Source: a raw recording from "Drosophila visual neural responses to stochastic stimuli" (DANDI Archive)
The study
The authors altered ion channel expression in single cell types of the fly motion-detection circuit and imaged neurons in the optic lobe of living flies during visual stimulation, to ask how input timing relates to the speed tuning of motion detection. T4 (light edges) and T5 (dark edges) are direction-selective; T4 receives excitation from Mi1 and Tm3 and inhibition from Mi4 and CT1.

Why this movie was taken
It is one recording of many, across manipulations and genetic controls, and was not chosen for what it shows. This female carries RNAi against the potassium channel slowpoke in Tm3. T4 and T5 express GCaMP6f (brighter when calcium rises); two-photon, 930 nm excitation. Left: fluorescence, fixed contrast. Right: dF/F against each pixel's 25th percentile in the clip, -68.6% (black) to +560.4% (white). The clip is the first 780 of 12762 raw frames, 4 averaged per frame (about 0.31 s), 0 to 59.69 s, assuming the stated 13 Hz (the series header says 3 Hz). Smoothed by 1 px; scale not recorded. What was shown, and when, is not stored. Stored frames appear motion-corrected; 20 raw frames were moved back, so black margins and jumps may occur. Horizontal stripes or uniform flicker are probably stray stimulus light. No structures are labelled.

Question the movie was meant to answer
Does calcium in T4 and T5 change during the session, and if so, where, when and how strongly?

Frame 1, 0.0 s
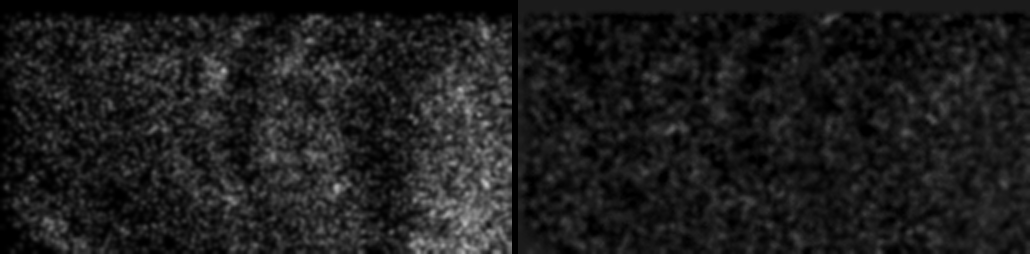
T4 and T5 neurons are filmed in a living fly's optic lobe, apparently near their resting calcium level. Each T4 dendrite in the medulla compares signals from neighbouring points in visual space, with Mi1 and Tm3 exciting it and Mi4 and CT1 inhibiting it. Because these inputs arrive with different delays, a light edge moving one way drives the cell more strongly than one moving the other way. T5 does the equivalent for dark edges in the lobula, and from other work both send axons to the lobula plate, sorted into layers by preferred direction.

Slowpoke is a calcium-activated potassium channel that helps repolarise neurons. Knocking it down in Tm3 should alter the time course of one excitatory input to T4, and so perhaps T4's speed tuning; T5 itself does not rely on Tm3 as a main input.

GCaMP6f marks a strong band of neuropil at one edge, separated by a dim gap from a weaker middle zone. These are probably different T4/T5 arbor layers, but resting brightness also reflects arbor density and expression, so I cannot assign them. The dF/F map shows only low, scattered speckle, including in the close-up, as expected from photon noise; no terminal or layer stands out as active.

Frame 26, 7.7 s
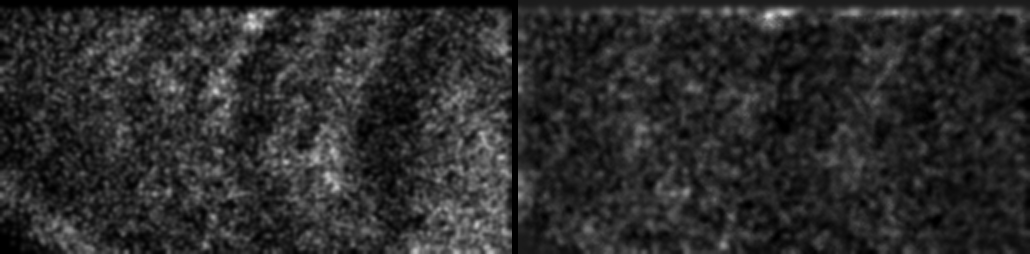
T4 and T5 arbors in the middle zone probably showed weak, local calcium fluctuations, but no layer gave a strong or lasting response. Small clumps of neurites there brightened at about 1.8 to 2.8 s, chiefly in the strand farthest from the dim gap, and again faintly at 3.7 to 4.0 s. They had mostly faded by 5.2 s, and a different part of the zone is modestly brighter now.

A second, non-biological rise runs underneath. Between 0 and 2.5 s the whole field, including the dim gap, gains a similar amount of light and then loses much of it. An addition that ignores how much indicator is present is probably stray light from the stimulus screen, so only clumps standing out from it count as calcium.

Patchy activity is what brief input to a few retinotopic columns could produce, since each T4 or T5 cell views only a small part of space. The tissue moves little here except at 3.7 s, but these signals are close to noise. The brightest dF/F hugs the motion-corrected margin, where the baseline is unreliable, although a compact spot there is now bright in fluorescence too. Without stimulus timing, none of this can be tied to vision or to slowpoke knockdown in Tm3.

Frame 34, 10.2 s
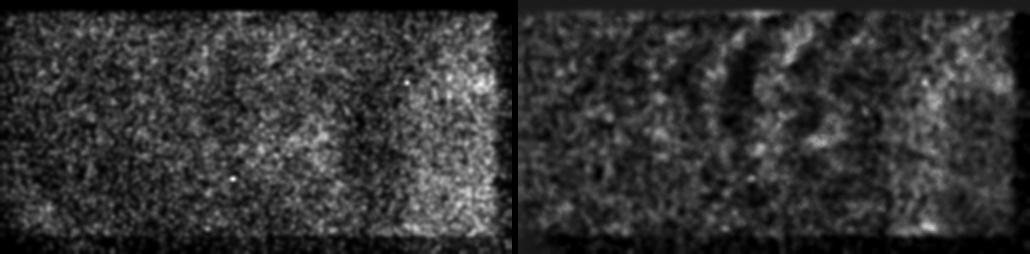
A small group of T4 or T5 neurites in the middle zone, in the strand beside the dim gap, probably had a brief calcium rise. A clump there brightens at 8.0 s, stays bright through 8.9 s with a matching local dF/F patch, and is weak by 9.8 s. The second strand out from the field's inner side lights weakly at 8.0 s too. The clump keeps its place relative to the surrounding anatomy, so sideways displacement does not explain it.

A compact spot where an oblique neurite meets the field margin is bright from 7.7 s, peaks at 9.2 s and is dimmer at 9.8 s. It is probably a real calcium rise in a branch extending out of view, though its dF/F amplitude is unreliable there.

From about 7.5 to 9 s the whole field also brightens, the dim gap included. That probably marks a brighter stimulus screen, so these arbors may be responding to a luminance change or a light edge. This is a guess, since the stimulus is not stored.

At 10.2 s the brain jumps: margins open on several sides, neurites blur, and dF/F forms paired bright and dark arcs and rises where the band meets the gap. I read this as displaced anatomy, not widespread T4/T5 activation.

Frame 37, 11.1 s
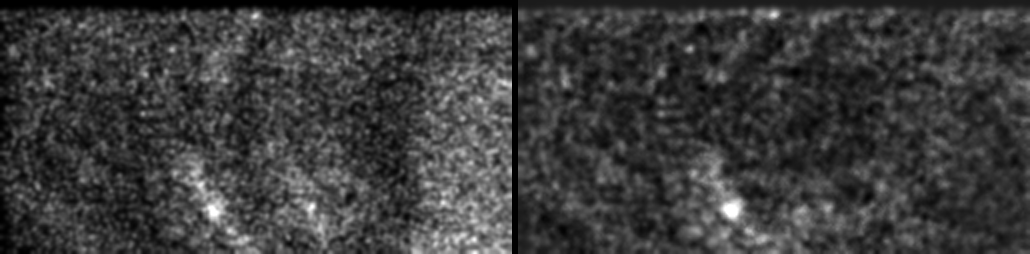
A wave of T4/T5 activity probably enters the middle zone from the margin opposite the compact spot seen at 9.2 s. The curved dF/F arcs sharpen at 10.5 s, when the brain is most displaced, then vanish by 10.8 s as it returns, which confirms that they were displaced anatomy.

A bright oblique neurite behaves differently. It first shows at that margin at 10.5 s and has very high dF/F by 10.8 s, when the tissue is almost back in its usual place. By 11.1 s the bright stretch has extended farther in along the same strand, the one farthest from the dim gap, with one compact swelling dominating. A dimmer clump in a strand nearer the gap advances in the same direction.

Between these last two frames the tissue itself moves only slightly, so the bright fronts are probably travelling through the arbors. Neighbouring T4 or T5 cells view neighbouring points in space, so an edge crossing the eye would recruit them in order. A process sliding into focus remains possible for a single frame. The strong band shows no sustained rise.

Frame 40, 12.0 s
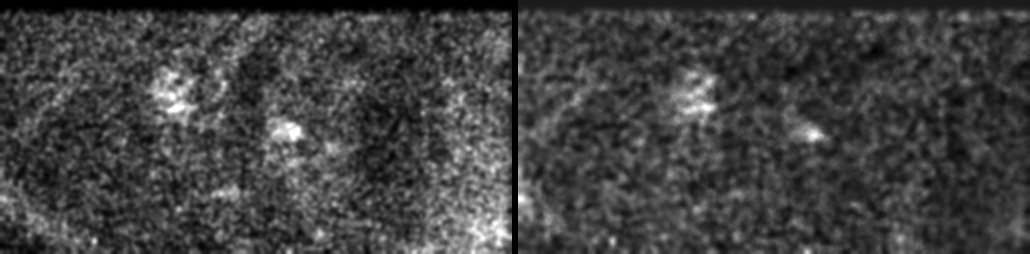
T4/T5 activity sweeps along two strands of the middle zone, away from the margin where it entered. Between 11.1 and 12.0 s the front in the strand farthest from the gap travels almost half the visible length of that strand, while the surrounding anatomy moves by less than a tenth of that distance. Displacement therefore cannot explain it.

The change is recruitment of new branches and fading of old ones, rather than one object being carried along. At 11.7 s the outer strand lights farther in while its earlier swelling dims. In the strand nearer the gap, one site holds from 11.4 to 11.7 s, and activity then moves to the next site by 12.0 s. By then the outer strand's front is ahead.

This is what an edge crossing neighbouring retinotopic columns should do to T4 or T5 arbors, with calcium rising as it reaches each cell's receptive field and falling behind it. The second strand, lying between these two, stays dark along its length, so the response is selective among arbors. The light reaching the whole field has been climbing too, probably a brightening screen. The strong band shows no matching local response.

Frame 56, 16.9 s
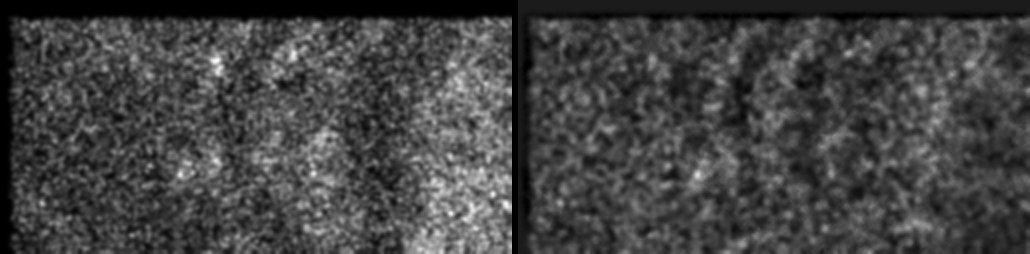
The T4/T5 sweep runs out at the margin where the compact spot had been, and the arbors then fall quiet. From 12.3 to 12.9 s the bright clumps reach that end in both active strands, and they are gone by 13.2 s. The sweep has crossed most of the visible strand length in about 2 s.

The clumps fade in place behind the front. Sites lit at 12.0 s lose most of their signal within about 0.3 to 0.6 s while the anatomy is still. GCaMP6f in hippocampal neurons halves in roughly 0.3 s after a short spike train (derived from PMC5138832), so indicator decay after a short calcium rise is enough to explain this.

From 13.5 to 16.0 s the middle zone shows its faint oblique neurites again. The whole field is still about twice as bright as near 7 s, gap included, so this raised level is probably screen light rather than T4/T5 calcium, and weak responses could be hidden beneath it.

At 16.9 s adjacent bright and dark dF/F streaks along those neurites mark another small tissue shift. A weak patch deeper in the middle zone brightens in both signals, but one appearance cannot separate calcium from motion.

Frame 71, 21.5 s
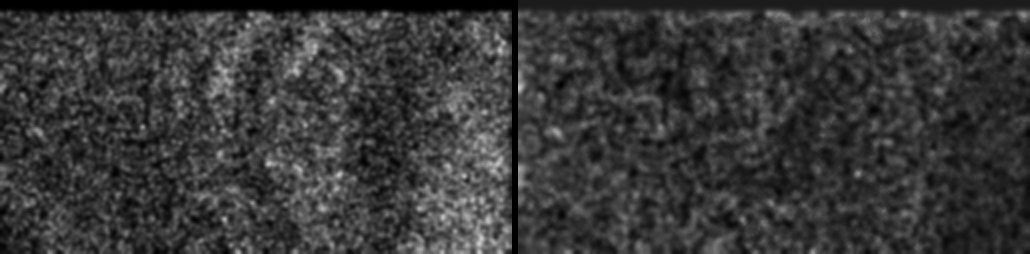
The T4/T5 arbors stay near resting calcium while the brain keeps making small back-and-forth movements. At 20.9 s both oblique middle-zone neurites and the strong band's edge show dF/F streaks together; by 21.5 s these are gone, yet the neurites remain faintly visible in fluorescence. Such outline-following changes point to displaced arbors rather than simultaneous calcium entry. The weak patch deeper in the middle zone at 16.9 s was gone by 17.8 s, and a small arc near the gap at 18.5 s was just as brief, so neither is secure activity.

The best candidate for a local calcium signal is a compact spot by the field margin, near the end of one oblique neurite. It is bright at 17.8, 19.1 and 20.0 s, but absent at 21.5 s although the margin lies in nearly the same place as at 20.0 s. Calcium in a single terminal or branch may have fallen, but a small axial shift could also hide it. The strong band gives no sustained rise.

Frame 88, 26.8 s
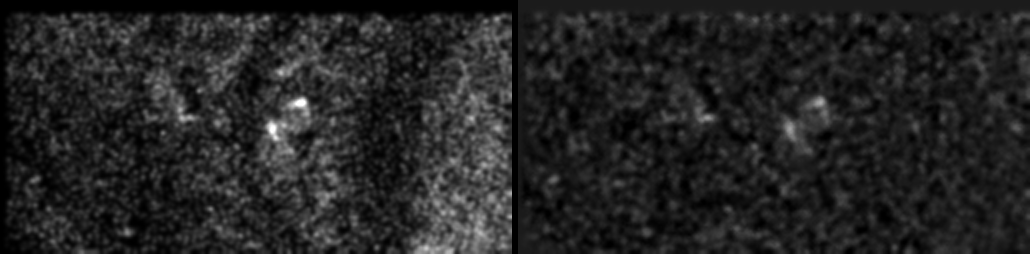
T4 or T5 arbors first carry a weak sweep, then a sustained local calcium rise. After the tissue shift at 22.5 s, a clump is bright at 23.1 s at the margin where the 10.8 s sweep entered. Activity then passes along the strand farthest from the gap, reaching its middle by 23.7 s and beyond by 24.0 to 24.3 s, while the tissue stays nearly still. It is the same strand and direction as at 11 to 12 s, but fainter.

The field's background light has been falling since about 21 s, whereas it was rising during the earlier sweep. A dark edge following the path of the earlier light edge would fit, and would suit T5 now and T4 then, but that is a guess.

By 24.9 s a row of swellings lights along the third strand, with the end nearest the spot's margin fading first. Two swellings hold their places from 25.8 through 26.8 s with matching dF/F, and a spot in the outer strand joins them. The tissue is displaced only at 25.5 s, so axial drift is a weak rival. This is stationary activity along a strand, unlike a sweep, and could be a response to motion in another direction. The strong band shows no comparable rise.

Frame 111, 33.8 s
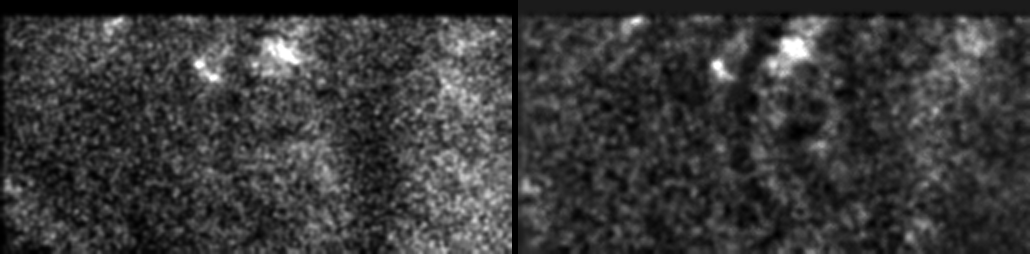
The T4/T5 arbors return to rest, then two strands switch on together and hold. The two swellings from 26.8 s fade in place by 27.4 s, before the tissue shift at 28.0 s, so calcium had probably risen and cleared there. dF/F outlines at 28.0 and 30.2 s mark displaced anatomy, and between them dF/F is almost flat.

By 32.0 s several sites brighten in the strand beside the gap, and by 32.3 s one joins in the second strand. They keep the same places through 33.2 s with the tissue nearly still, so this is probably sustained calcium. The sites in the strand beside the gap match those lit at 8.0 to 8.9 s, which suggests that the same cells answered a repeated event. Both times the light reaching the whole field was climbing, probably from the stimulus screen.

At 33.2 s a branch of the outer strand flares at the field margin. By 33.8 s clumps at that margin dominate the second and third strands with strong dF/F. The brain is displaced in that frame, so dF/F exaggerates them, and the strong band's patchy gain is displacement.

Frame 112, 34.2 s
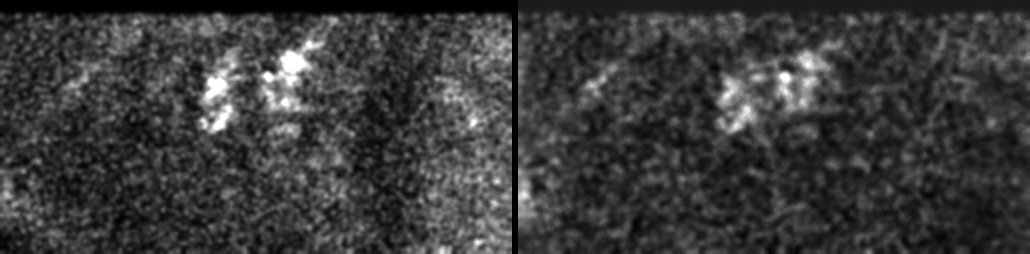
Calcium is probably elevated along two clusters of T4 or T5 neurites in the middle zone, and this is stronger evidence than at 33.8 s. The dim gap and bright clumps shift together, apparently bringing the tissue back toward its usual place, and the strong band's patchy dF/F gain disappears, supporting the earlier reading that it came from displacement. Yet both clusters stay bright in fluorescence, with several swellings now lit along each process and matching dF/F above the surrounding noise.

Peak dF/F falls in places although fluorescence remains high, probably because these arbors now lie over pixels with a brighter resting baseline; it need not mean that calcium is clearing. A weaker oblique neurite farther from the gap also appears in both signals. Shared visual drive to several neighbouring columns could produce this pattern within about 0.3 s, but an axial shift could also bring more branches into focus. Persistence and in-place decay would favour calcium.

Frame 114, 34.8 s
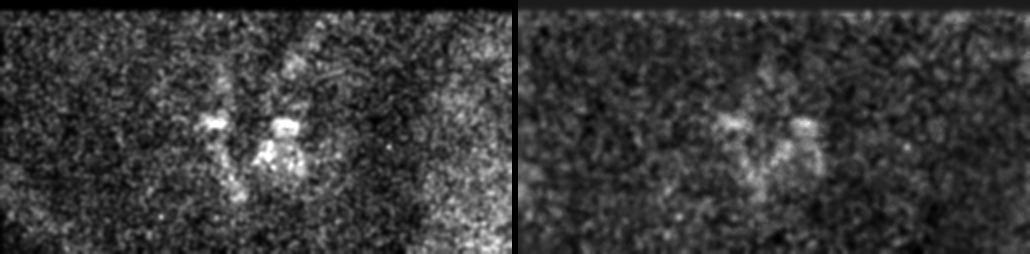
T4 and T5 arbors in the middle zone are being activated one after another, in an order that runs away from the field margin. The clusters that were bright nearest the margin at 34.2 s have faded by 34.5 s, when a compact clump dominates each strand and local dF/F reaches the top of its scale. By 34.8 s those clumps are weaker, and branches farther along each strand have brightened, including a crescent in the one nearer the gap.

The anatomy hardly moves over these frames, so displacement does not explain the order. A moving edge crossing neighbouring retinotopic columns would recruit cells in this sequence, with GCaMP6f fading behind it.

This sweep runs the opposite way to the one at 11 to 12 s. The earlier sweep lit the strand farthest from the gap, and this one lights the second strand instead, while the third takes part in both. Other flies of this study, including one carrying the Tm3 driver without knockdown, show sweeps of opposite direction in the same two time windows, so a shared stimulus is the likely cause. Strands with opposite preferences would suit neighbouring lobula plate layers: each T4 or T5 subtype sends its axons to one of four layers, one per cardinal direction (PMC6361130). That identification is a guess. The strong band still shows no clear rise.

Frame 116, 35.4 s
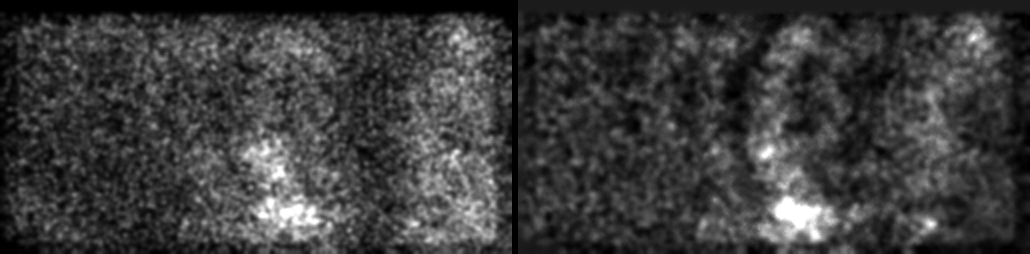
The wave of activity along the T4/T5 arbors moves on to branches still farther from the margin where it began. At 35.1 s the compact clumps have dimmed at their old sites, while a broad patch of signal lies farther along the third strand and a weaker one along the second, with the anatomy still in place. That fits GCaMP6f fading behind a travelling calcium rise.

At 35.4 s a strong clump appears farther along again, mainly in the third strand, bright in both signals, while the other strand has largely faded. The brain jumps in this frame: margins open, and dF/F arcs trace the middle zone and the strong band, as at 10.2 s. Those arcs are displaced anatomy, and they inflate the clump's dF/F.

The jump does not undo the sweep, however. It carries the tissue back toward the margin where the sweep began, opposite to the activity's advance. Measured against the anatomy, the front keeps moving along the strand, somewhat faster in this last step. Tilt during the jump may alter how much of the clump is in focus, but it is a weak explanation for a sequence already four steps long.

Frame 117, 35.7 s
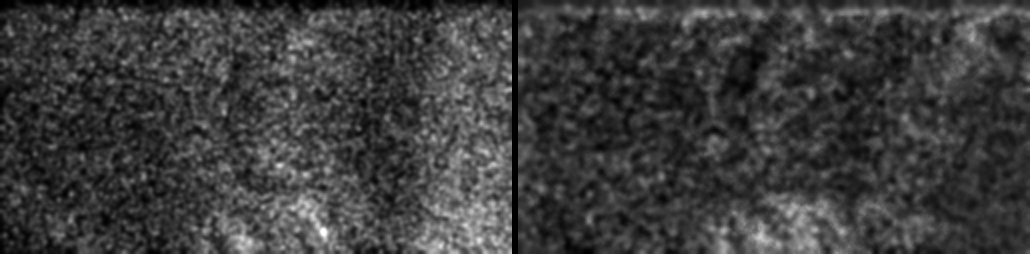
T4/T5 arbors in the middle zone retain some raised calcium at the margin opposite the sweep's start, while the rest of the zone is near rest. The strong clump from 35.4 s has given way to weaker, broader signal: fluorescence shows a patch in each strand by that margin, with moderate dF/F spreading across both. That is where a sweep through neighbouring columns would leave the field, so it supports the sequence seen since 33.8 s.

The tissue has also shifted partly back. The gap and strong band move, and the dF/F arcs disappear, confirming that they were displaced anatomy. The clump's site loses about two-thirds of its signal within 0.3 s. Sites passed earlier in this sweep fell nearly as steeply while the tissue was still, so much of the drop can be calcium clearing and indicator decay, with some contribution from movement. The strong band looks brighter in fluorescence but has nearly flat dF/F, so this is its usual level returning rather than activation.

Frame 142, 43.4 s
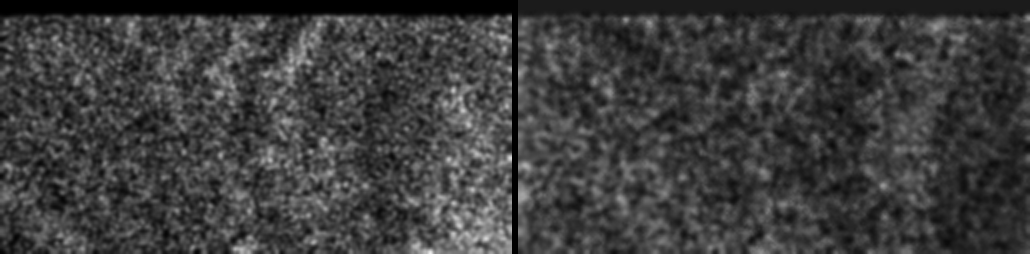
The T4/T5 arbors settle back near resting calcium after the sweep, and no second one is seen. The signal left in both strands at 35.7 s, by the margin opposite the sweep's start, weakens at 36.0 s and is gone by 36.3 s while the anatomy stays in place, as expected of calcium and indicator decay.

One neurite in the middle zone, far from the strong band, is the only new candidate. It stands out at 38.2 s with a small spot of matching dF/F and is lost by 39.4 s, although the gap has barely moved. Brief calcium entry in one arbor is possible, but so is an axial shift.

The whole field meanwhile sits at a raised, even brightness, the dim gap included, as it did from 13 to 21 s. This is probably screen light, and it lifts dF/F everywhere without meaning that calcium is high.

At 40.9 s, dF/F arcs again outline the neurites and the band's edge, then disappear by 42.2 s, so I attribute them to displacement. At 43.4 s the oblique neurites remain visible near the margin with almost flat dF/F, consistent with resting fluorescence. The strong band shows no sustained rise.

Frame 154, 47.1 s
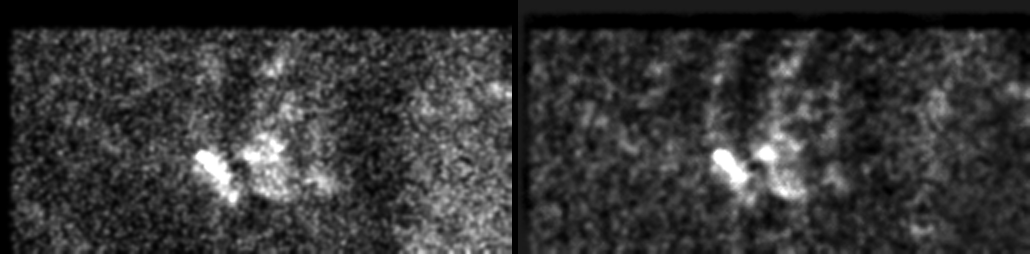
T4 or T5 arbors in the middle zone are being activated in sequence again, in the same direction and in the same two strands as at 34 s. After about 2 s near rest, one branch of the strand nearer the gap brightens at the field margin at 45.8 s. By 46.2 s both strands are lit, and by 46.5 s three swellings farther along the nearer one are bright while the first site has dimmed. By 47.1 s activity lies farther still, with strong dF/F in both strands and a weaker branch toward the gap.

The anatomy hardly moves up to 46.8 s, so displacement cannot carry the signal this far. The shift at 47.1 s adds the faint neurite outlines and inflates dF/F, but does not make these clumps. The pace is close to that of the sweep at 34 s. Such repetition suggests a stimulus crossing neighbouring columns again, not a chance tilt.

The background light was rising before the sweep at 34 s and is falling around this one. A light edge and then a dark edge moving the same way could produce that, recruiting T4 and then T5, which share lobula plate layers by preferred direction. This is a guess, because both cell types carry the indicator. The strong band shows only patchy gain, so activation remains local.

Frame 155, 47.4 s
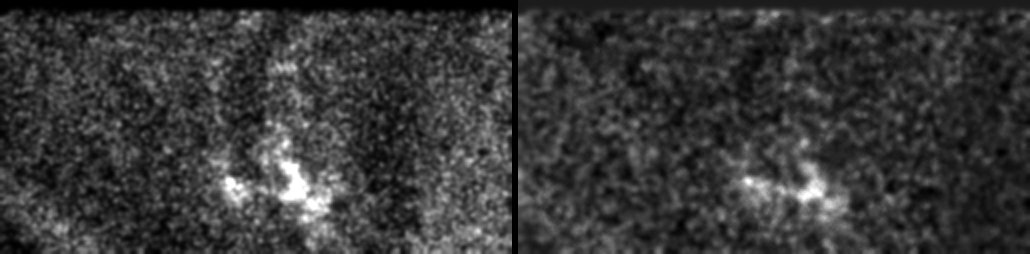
T4 or T5 activity is probably passing its peak in the row farther from the gap while it continues in the row nearer the gap. The farther row's large clump has shrunk to a small spot with a faint trail. In the nearer row, the broad, ring-like cluster is replaced by a compact bright branch, and signal extends toward the gap and away from the margin where the sequence began.

The tissue also shifted back: the band's edge moves in roughly the same direction as the clumps, and the faint neurite outlines lose their dF/F, confirming that those were displacement. I therefore would not count this whole step as travel through new columns. Simple translation does not explain one row dimming as the other gains raw brightness, though tilt could. The lower dF/F in the nearer row probably reflects a brighter baseline beneath it, and need not mean calcium is clearing. The strong band's dF/F is nearly flat, so activity remains local.

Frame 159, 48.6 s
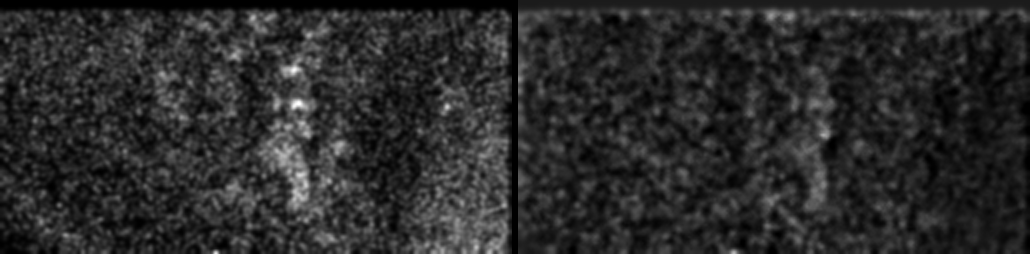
The second sweep has passed, but T4/T5 arbors in the strand nearer the gap stay active. The intense clumps drop sharply by 47.7 s. In the farther strand the signal is almost gone. In the nearer strand the clump's site keeps around 40% of its peak and holds that level through 48.6 s, with the tissue close to its place at 47.4 s. A fall and then a plateau suggests renewed or continuing calcium entry rather than indicator decay alone.

From 48.0 to 48.6 s several swellings light together along most of this strand, back toward the margin where the sequence began. They had been near baseline before the sweep, so they are not merely resting varicosities back in focus. They keep their places, much like the stationary rise in this same strand at 25 to 27 s, which also followed a sweep.

Their dF/F looks weak partly because the background light is falling at the same time, which lowers the measured change. Both stationary rises came as that light fell, so these arbors may answer a darkening or a movement in another direction. The strong band stays near baseline.

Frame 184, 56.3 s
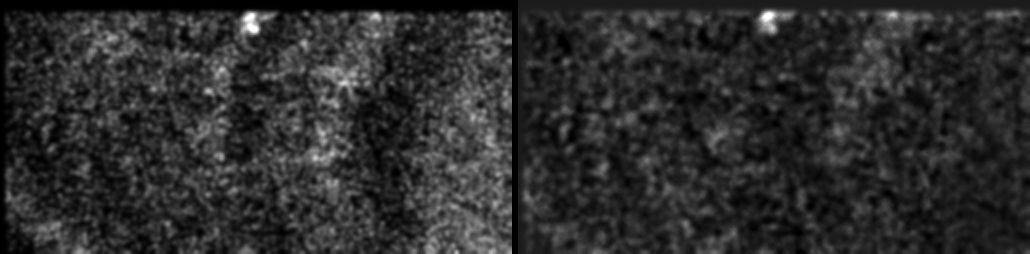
The T4/T5 strand nearer the gap stays active until about 50 s, then the arbors rest, and then other branches switch on. Its swellings remain bright at fixed sites through 49.5 s, weaken by 50.5 s and are nearly gone by 51.1 s. Having lasted about 2.5 s, they held raised calcium rather than a brief residue of the sweep. The arbors then stay quiet: dF/F is nearly flat through 55.1 s while resting fluorescence still outlines the neurites.

By 56.0 s a compact clump is bright in both signals where an oblique neurite meets the margin, and it persists at 56.3 s. It lies where the compact spot glowed at 7.7 to 9.8 s, which preceded a sweep from the opposite margin. The sweeps at 34 and 46 s began at this margin, so the clump alone does not say which way activity will run.

A broad gain also appears in the strand beside the gap from 55.7 s and stays at 56.3 s, when the tissue is back in place. Its sites are those lit at 8 and 32 s, so it is probably a real, recurring calcium rise. As on those occasions, the background light is climbing. The strong band shows no clear rise.

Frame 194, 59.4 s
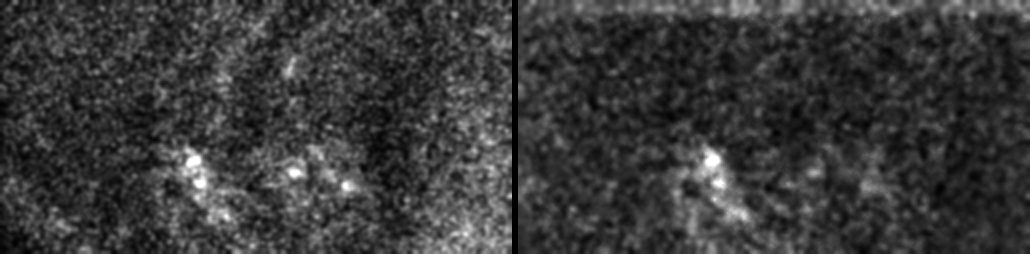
T4 or T5 arbors in the middle zone are activated in sequence again, this time from the margin opposite the start of the 34 and 46 s sweeps, as at 10.8 s. Beforehand the strand beside the gap keeps its raised sites through 57.5 s with little tissue movement, so that gain was probably calcium; only the dF/F arcs at 57.8 s mark a real shift. The clump at the other margin stays put for about 2.5 s and is nearly gone by 58.8 s.

A new clump lights at the entry margin, faintly at 58.5 s and strongly by 58.8 s. By 59.1 s it extends inward, and by 59.4 s several swellings are lit farther along the strand most distant from the gap, with strong dF/F, while weaker spots appear in strands nearer the gap. The anatomy moves very little over these steps, so displacement does not explain the order.

The sequence repeats what happened about 48 s earlier: spot at one margin, sites beside the gap, then a sweep from the other margin in the outermost strand. A stimulus cycle repeating over that time would explain it. Sweeps in this direction light the outermost strand and opposite sweeps the second, as direction-selective arbors should. The strong band shows no sustained rise.

